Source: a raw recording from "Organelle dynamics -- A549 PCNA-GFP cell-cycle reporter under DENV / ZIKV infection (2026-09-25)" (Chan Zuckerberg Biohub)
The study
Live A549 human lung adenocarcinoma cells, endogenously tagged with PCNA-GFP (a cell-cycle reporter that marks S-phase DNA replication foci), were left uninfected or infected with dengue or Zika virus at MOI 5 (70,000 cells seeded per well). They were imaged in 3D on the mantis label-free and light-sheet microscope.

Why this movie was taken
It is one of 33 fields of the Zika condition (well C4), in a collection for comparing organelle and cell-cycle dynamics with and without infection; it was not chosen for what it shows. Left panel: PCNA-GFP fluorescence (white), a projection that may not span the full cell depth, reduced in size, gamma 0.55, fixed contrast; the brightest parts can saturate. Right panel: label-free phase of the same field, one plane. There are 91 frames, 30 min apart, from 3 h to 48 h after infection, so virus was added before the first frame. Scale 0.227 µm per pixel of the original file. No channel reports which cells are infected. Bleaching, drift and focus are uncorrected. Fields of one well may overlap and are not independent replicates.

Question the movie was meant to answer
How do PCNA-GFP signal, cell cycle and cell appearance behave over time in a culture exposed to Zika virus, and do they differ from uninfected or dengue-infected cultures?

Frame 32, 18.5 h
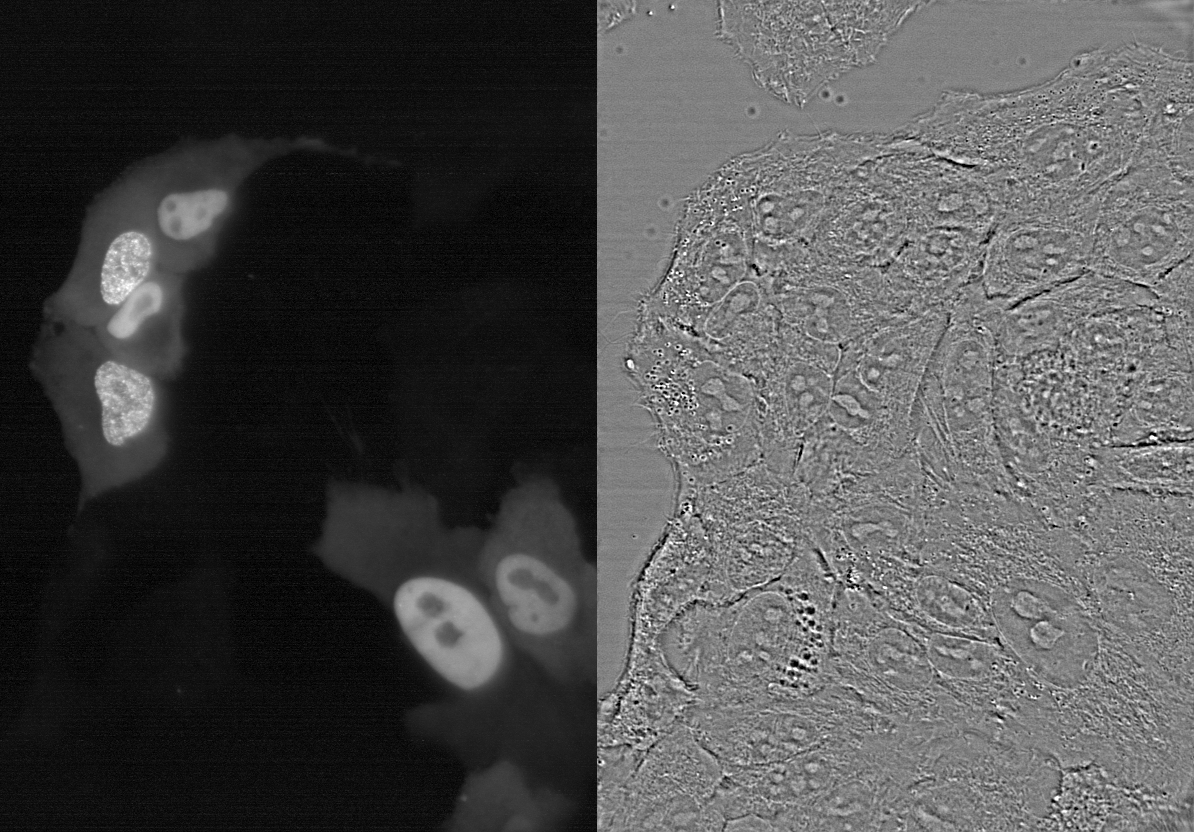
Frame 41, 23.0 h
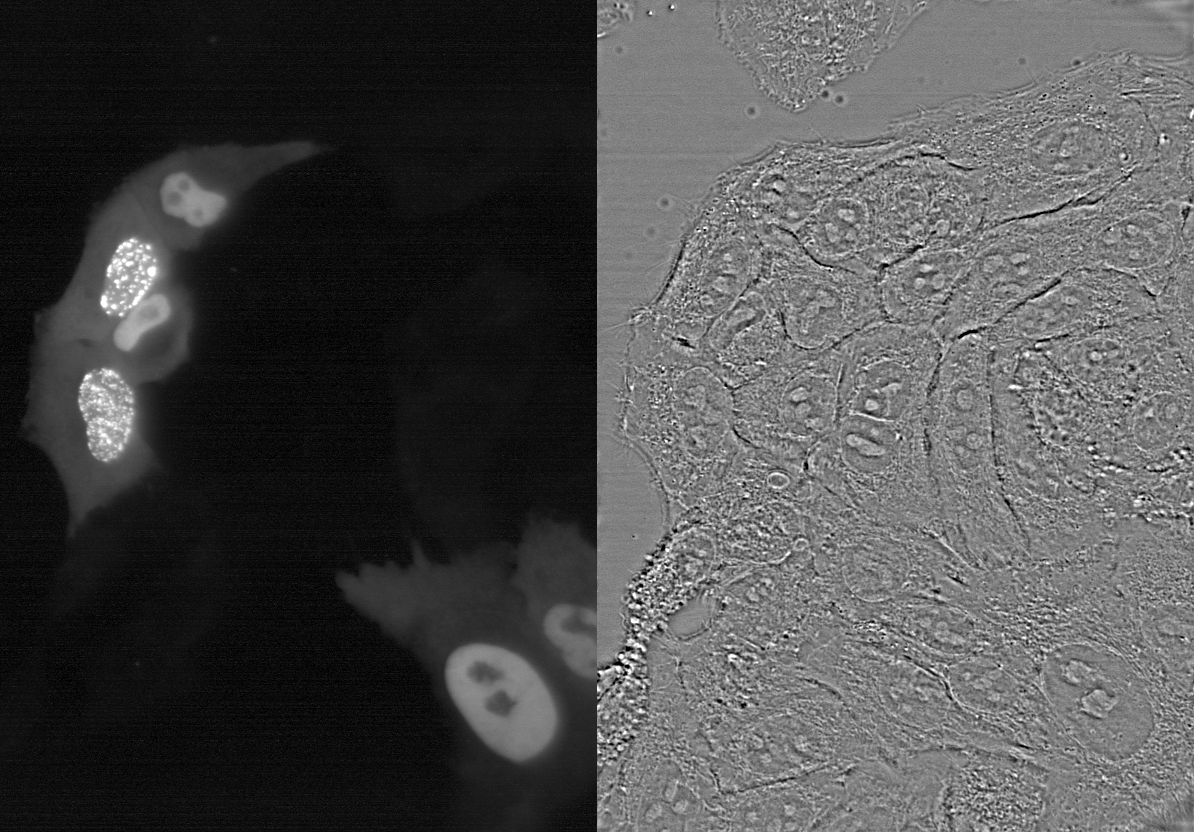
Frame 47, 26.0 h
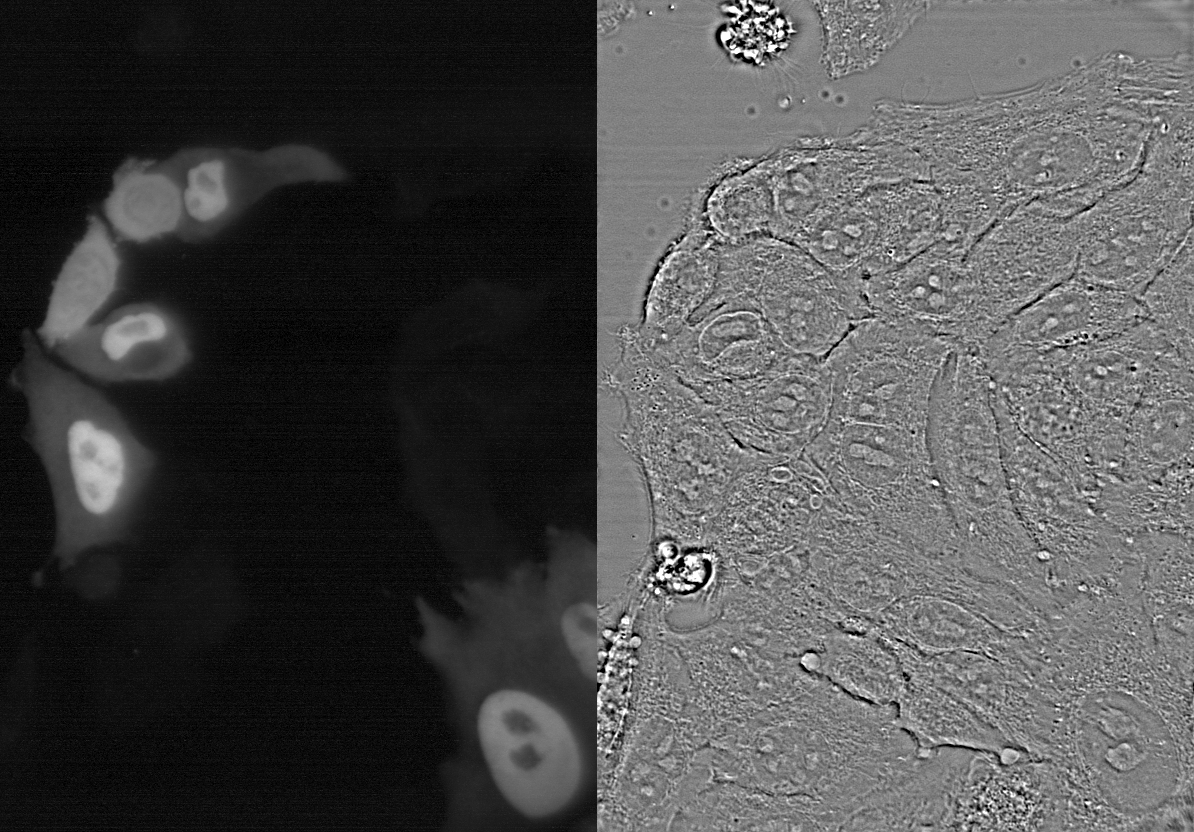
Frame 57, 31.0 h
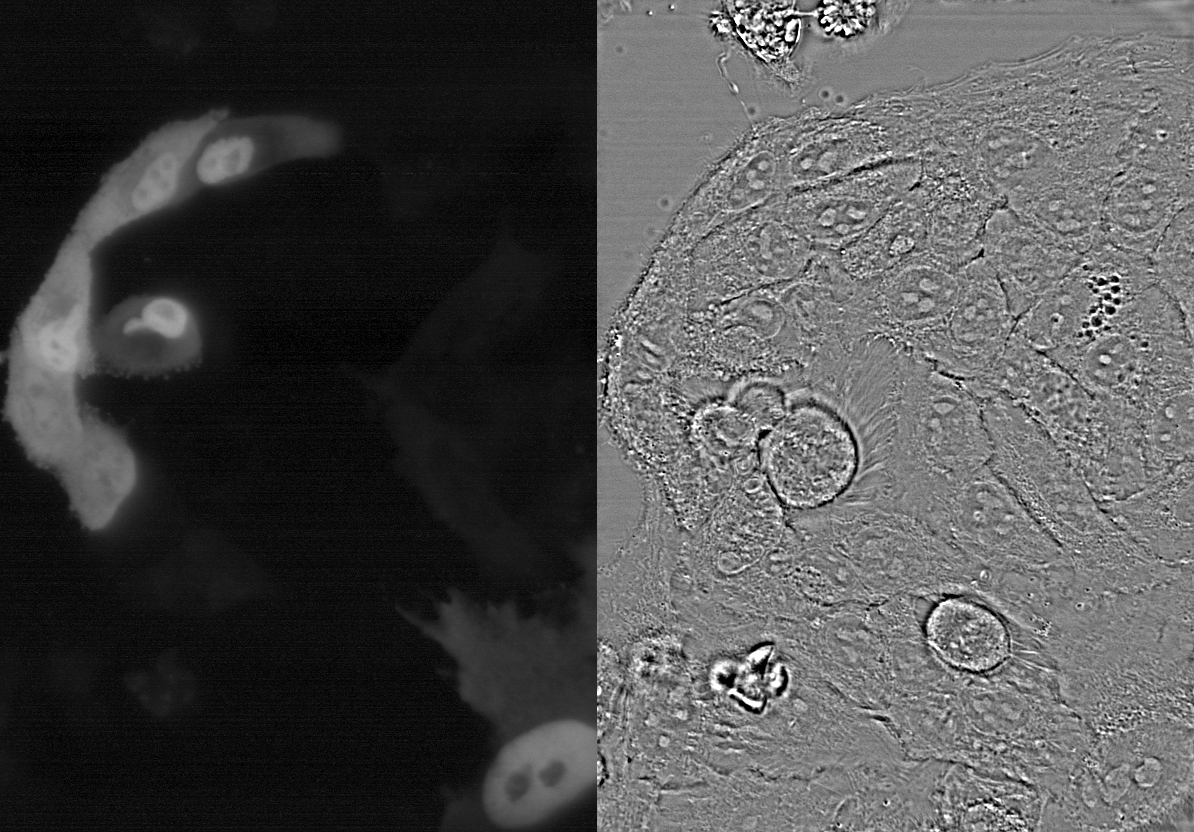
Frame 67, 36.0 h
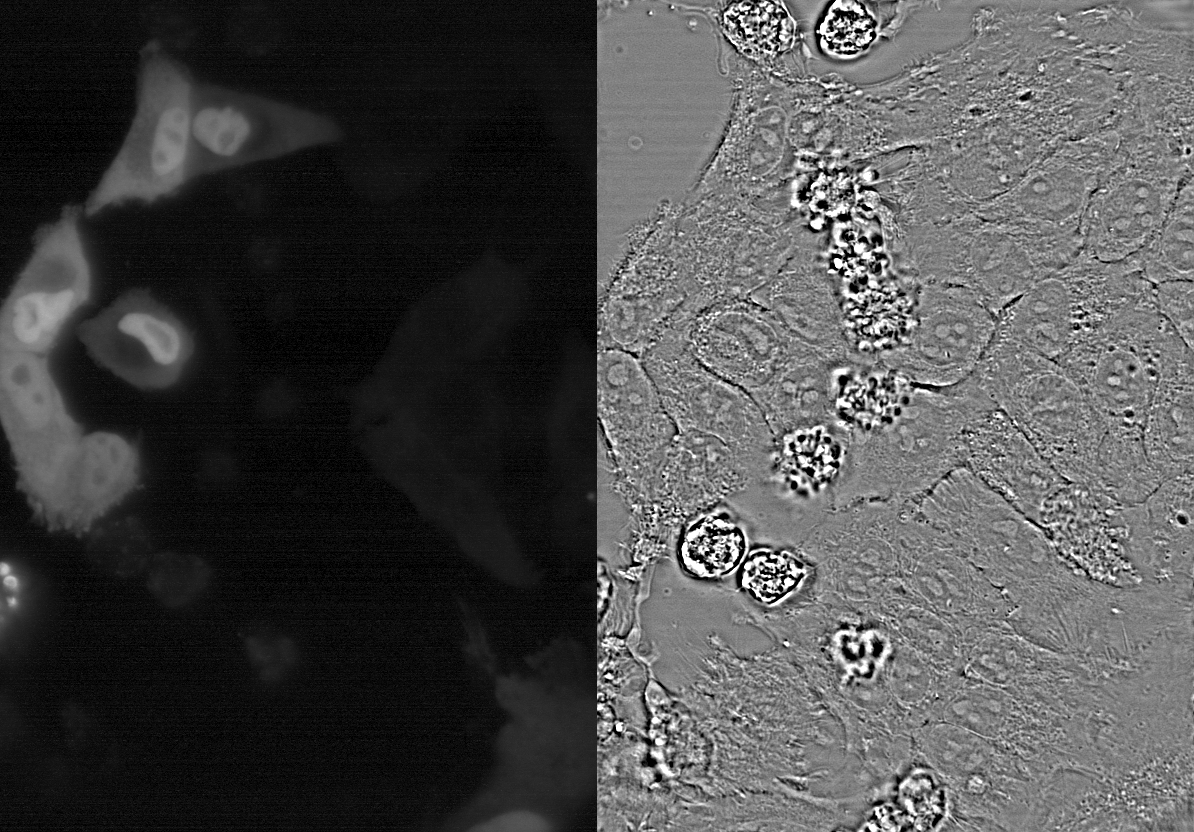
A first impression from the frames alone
The rounded body that indents the nucleus could be an engulfed GFP-dim neighbour (cell-in-cell), not only a viral compartment. Seen: a rounded PCNA-poor body about the size of a nucleus appears beside the nucleus by 17-18 h. The nucleus bends, pinches and becomes a crescent pressed to one edge. In phase the body is granular, not an empty vacuole, and it becomes sharply bounded by 41-42 h before the cytoplasm vacuolates. Established: a crescent host nucleus wrapped around a round granular inclusion is the classic look of entosis or cell cannibalism, and clustered flavivirus replication membranes can also indent nuclei. Inference: most cells here are GFP-dim, so an engulfed neighbour or dead-cell remnant would look PCNA-poor. Late vacuolation could then be lysosomal digestion or ER swelling. The notes considered a viral compartment, organelle cluster or vacuole, but not this.

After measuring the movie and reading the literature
Zika-culture nucleus bends around a grainy body
In one cell of a Zika-exposed culture, a grainy mass forms beside the nucleus and bends it into a crescent; it resembles the virus's known membrane factory more than a swallowed cell, but no marker was available to prove either.

The deciding tests could not be run: no viral, ER, lysosome, membrane or DNA marker and no 3D stack is available here. What follows concerns one cell.

The observation is real. The nucleus is oval at 12-13.5 h, bean-shaped by 17-18 h, notched around a granular domain by 20-21 h and a crescent at the cell edge after about 39 h. After correcting for display gamma, the body has mostly 0.5-0.65 of local cytosolic GFP from 18 to 44.5 h, against a method floor of 0.67-0.75 beforehand; at 26-27 h it was 0.65-0.66, not clearly distinct.

The engulfed-neighbour reading is not supported. Phase frames 18-51 were each seen at least once. Granular cytoplasm already at that site around 14.5 h appears to condense in place; I saw no entering cell, second nucleus, nucleolus or clear space. Late clear vacuoles lie around the body, which is still visible at 48 h. Out-of-plane entry remains possible, and partial GFP loss does not separate the two readings.

A flavivirus replication compartment fits better. In Zika-infected A549 cells replication vesicles and ER cluster beside the nucleus, in about 80% of infected cells by 24 h, and live ER imaging elsewhere shows such clusters growing and merging. Place, timing and texture match. Viral cause, ER content and the mechanics of bending are untested; a non-viral aggresome could look the same.

A similar S-phase nucleus appears in 1 of 2 other Zika fields; the other has lobed nuclei only. I noted no such body in 2 uninfected fields, but they were sparsely sampled and one contains notched nuclei not examined closely. Zika fields share a well. No difference in rate between conditions is claimed.

Several measurements did not back the visual story. The GFP-dim area did not grow steadily (84 um2 at 19 h, 20 at 26 h, about 35 late). Nuclear solidity did not fall after 26.5 h. The field-wide shape screen was no worse in Zika than in one uninfected field (0.75 against 0.63-0.65). Early bending could not be segmented.

Could processing create it? The fluorescence projection can overlay cells and fill the body with GFP from above or below, so the exclusion ratio and apparent enclosure are affected. The nuclear notch and granular domain coincide in two separate channels and move with the cell over many frames, so projection or excerpting alone is unlikely. Phase is one plane, so focus changes could sharpen its edge.

Nearest opened paper: PMC13288479. What remains new is only a label-free time course of one look-alike cell, hence the low score.

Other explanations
(1) Engulfed GFP-dim neighbour or remnant, about 6%. For: crescent nucleus round a rounded mass; GFP-dim neighbours abundant; partial GFP loss is equally expected. Against: every phase frame from 18 to 51 (11.5-28 h) was viewed at least once across checks, and no entry, second nucleus, nucleolus or surrounding clear space was seen; the body lacks the strong contrast of dying cells in the field. Only one plane at 30-min intervals, so out-of-plane entry is not excluded. (2) Non-viral aggresome or organelle cluster in a stressed or abnormal cell, about 18%: nothing here separates it from (viral) clustering; the crowded notched nuclei of an uninfected field keep it alive. (3) Neighbour pressing from outside or overlapping, about 4%: host GFP lies on the outer side of the body in frames 31-78, but the projection could superimpose cells. (4) Fluid vacuole, about 2%: the body is granular, unlike the clear vacuoles after 41 h.

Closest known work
Nearest, opened (passages): PMC13288479. Same cell line and virus; replication vesicles and ER cluster on one side of the nucleus, about 80% of Zika-infected A549 cells by 24 h, with aggresome dye colocalising at 30 h. Differs: fixed immunofluorescence; nuclear indentation not found in the passages read. Left as new: only a label-free/PCNA time course of one look-alike cell. PMC10754076 (opened, passages): live ER imaging of Zika compartments growing, merging and converging by the nucleus, 50-300 um2; differs: ER reporter, not A549 in the passages read. PMC13517270 (opened, passages): large toroidal or spherical compartment by the nucleus in SNB-19 and HEK293T; NS3 sufficient; fixed cells. Not opened, abstracts only: PMC5915449 and PMC7708840 (perinuclear factory, dense central ER matrix); PMC10907354, PMC12523579, PMC7563411 (crescent host nucleus in entosis; two describe a large space or vacuole around the inner cell). Recalled work on kidney-shaped nuclei and vacuolating death in Zika infection was not found by search and is a lead only.

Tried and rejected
Automatic tracking merged the nucleus with its neighbour and was lost after 24 h. The solidity screen failed: fraction below 0.9 late in the movie was 0.75 in uninfected 0384, 0.17 in uninfected 0159, 0.63-0.65 in the three Zika fields and 0.38 in dengue; touching nuclei merge, and it cannot support a Zika effect. Area of the GFP-dim patch gave no steady growth. The GFP dip before 18 h is method floor, not an early body. A dengue nucleus notched at frame 91 was rejected as a repeat because an adjoining cell presses there.

